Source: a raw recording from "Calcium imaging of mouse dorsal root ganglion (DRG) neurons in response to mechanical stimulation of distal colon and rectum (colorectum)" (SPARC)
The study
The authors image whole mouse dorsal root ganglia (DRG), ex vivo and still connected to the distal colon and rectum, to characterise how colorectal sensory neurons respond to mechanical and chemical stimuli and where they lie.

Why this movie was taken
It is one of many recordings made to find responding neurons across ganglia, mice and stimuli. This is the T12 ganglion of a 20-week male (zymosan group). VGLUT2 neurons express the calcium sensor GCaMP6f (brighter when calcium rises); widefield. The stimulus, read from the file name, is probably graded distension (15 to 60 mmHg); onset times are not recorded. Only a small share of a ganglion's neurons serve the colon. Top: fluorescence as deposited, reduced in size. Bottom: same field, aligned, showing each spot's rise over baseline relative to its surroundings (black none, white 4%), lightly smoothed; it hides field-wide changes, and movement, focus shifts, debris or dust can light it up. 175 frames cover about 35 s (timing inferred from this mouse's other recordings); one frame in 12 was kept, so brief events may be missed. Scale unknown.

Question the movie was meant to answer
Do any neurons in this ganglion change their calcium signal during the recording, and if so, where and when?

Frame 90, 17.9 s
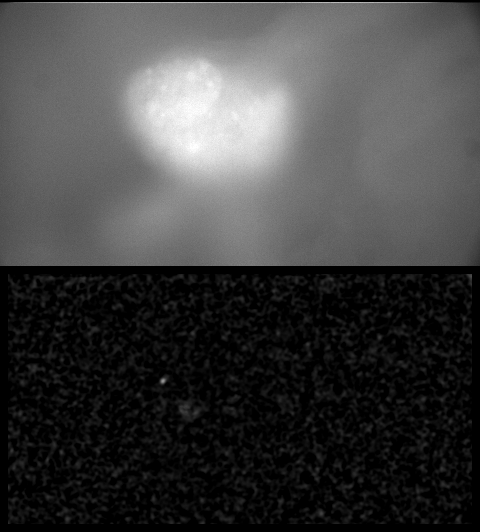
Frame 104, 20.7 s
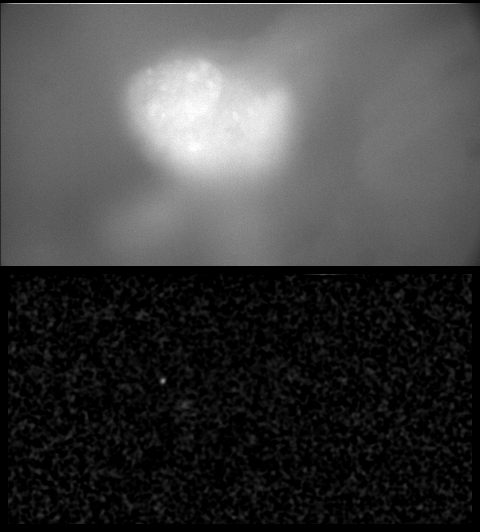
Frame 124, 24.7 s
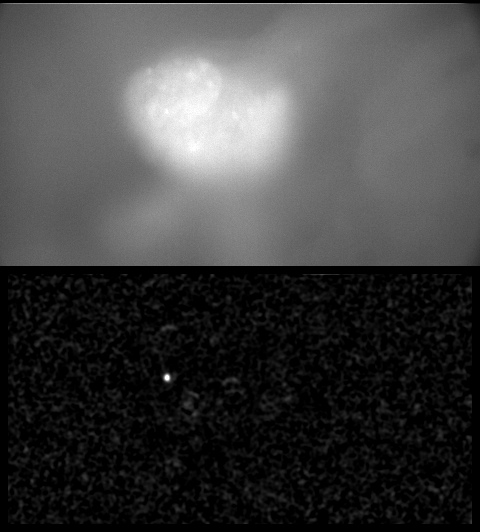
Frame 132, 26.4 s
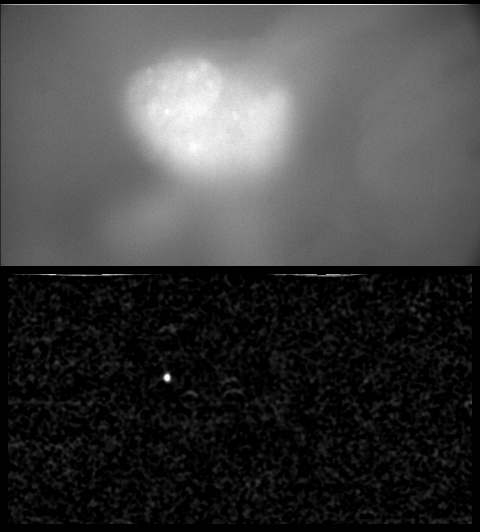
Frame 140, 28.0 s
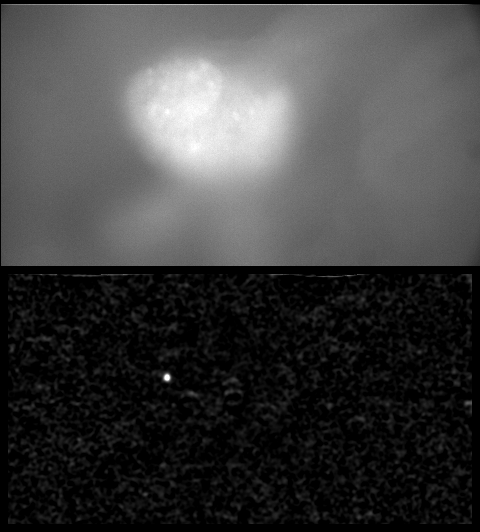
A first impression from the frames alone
Activity passes from one small neuron to its immediate neighbour within about a second. Frames: the first spot fades from more than 4% to about 1% by 21.7-22.3 s. A second spot, about one spot width away, appears at 21.9-22.1 s and jumps to about 7% by 23.5 s. Both stay fixed on the tissue. Few neurons in this ganglion respond, so two neighbours active back to back is notable. Known from other work: neighbouring DRG somata can influence each other through satellite glia, gap junctions or released ATP, and such coupling is reported to increase after inflammation; this mouse is in the zymosan group. Inference: the handover could be local coupling or suppression, two afferents with different thresholds, or coincidence. The first spot faded before the second became strong, so subtraction of a bright neighbour does not explain its initial loss. It could hide a weak later signal from the first cell.

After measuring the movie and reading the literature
Two neighbouring spots: handover in one recording only
Two tiny neighbouring spots in a mouse sensory ganglion, probably nerve cells, light up one after the other in this recording, but in the one comparable recording of the same ganglion they glow together for two to three seconds, so a handover is not a fixed rule for this pair.

Does activity pass from one small sensory neuron to its neighbour in a T12 ganglion of a zymosan-group mouse? The decisive tests, full-rate repeats with known pressure times and a blocker, cannot be run here. What follows concerns one pair in two recordings.

The sequence is real in the main movie. Two compact spots lie about 5 pixels apart near the lower edge of the upper-left lobe, separable in plain fluorescence. Tissue jitter is under a pixel in the frames printed and the alignment border does not change across the switch. Spot A is last strong at frames 100-106, about 4%. Spot B climbs from about 1% to nearly 7% by frames 117-122 and then holds about 10%, a lower bound because its pixels are close to the camera's display limit. A is slightly above a placebo level as B starts, then indistinguishable or nearly so.

The link does not hold up as a rule. In the main movie A falls in three episodes and B rises only after the last. In the only other recording of this layer, under mucosal shear, both sites light again, but A stays on as B rises at frames 26-30. Site A remains 10-18 grey levels above its later level through frame 42, against at most 2 at seven equally distant control positions. That is two to three seconds together, so only one of two clear rises of B followed A's offset. The overlap also argues against one source that moved, and display smoothing or frame skipping could not create it.

Some measurements point the other way. A is low for most of B's plateau in both runs, it decays after B rises under shear, and A rises as B falls at the start of that movie. Slow suppression is therefore not excluded. Shear is also a different stimulus from distension, so the overlap shows that order and gap vary, not that the first sequence was chance.

The most likely explanation, about 75%, is two neighbouring afferents following their own endings in the gut wall. The group's paper describes cells with different thresholds and stimulus preferences, tested with 5 s pressure steps and shear. Which class each spot belongs to, and that they are colorectal neurons at all, is inferred. Two parts of one neuron remain possible.

Colonic inflammation does increase coupling among satellite glia near colon neurons (review passages), but nothing measured here requires it. Neighbour timing was not seen in the source paper passages read. Only the timing of this pair is new, and it is ordinary.

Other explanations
1) Local coupling exciting B, or B slowly suppressing A: about 8%. For: adjacency, zymosan group, A low during most of B's plateau in 2 of 2 runs. Against: A falls before B rises in the main movie, A's earlier falls are not followed by B, 2-3 s of joint activity under shear; no blocker or repeat. Fast obligatory handover is excluded for this pair by the one overlap (1 of 2 rises). 2) Two parts of one neuron (soma and process), or a soma and glia: about 8%; widefield optics cannot exclude it; VGLUT2-driven expression makes glia unlikely; different time courses argue against one spike train. 3) One source that shifted, refocused or drifted: about 4%. Against: both sites recur in a second recording and are lit together there. 4) Projection, alignment or clipping artefact: about 2%. The contrast panel is smoothed and neighbour-subtracted, but both spots are in the unsubtracted fluorescence panel. Keeping one frame in 12 could hide brief events and blur order below 0.2 s, but not a gap of several kept frames or an overlap of over ten. Clipping of B distorts its amplitude, not A's presence. The remainder is unassigned.

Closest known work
Nearest opened: PMC7991386 (opened in part): same preparation; classes differing in threshold and stimulus preference could give sequential neighbours; it does not analyse pairs in what was read. PMC6513768 (passages): same group, L6 map, high-threshold cells cluster caudally, other classes spread; no pair coupling in the passages. PMC4602093 (passages): review; colonic inflammation raises dye coupling among satellite glia near colon neurons and neuronal excitability; no sequential firing of neighbours in the passages. PMC5017920 (Kim 2016, not openable): title only, coupled activation of sensory neurons; from memory, simultaneous rather than sequential. PMC4549732, PMC9330736: search openings only. Left as new: only the timing of this one pair, which is not a general result.

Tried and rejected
Uncorrected high-pass fits of the main movie failed for weak spot A because static structure dominates; baseline differences were used instead. Some two-source fits in a check did not converge or put a source elsewhere, including the shear difference for frames 5-20 against 61-80 (frames 29-34 raw also gave no source at A); the fixed-site placebo fit of a check replaced them. A later rise at A in the shear movie (after about frame 95) is not used, since a broad cell near (118, 157) spreads over it. The two-source percentages for the shear movie go negative (A -1.0% at frames 60-75), an effect of the baseline choice and clipped B, so differences with placebo are preferred. Deeper-layer movies are not strict tests (defocus, bright cell at (100, 172)). A search for close pairs in other movies found few and missed spot A itself, so it gives no base rate.

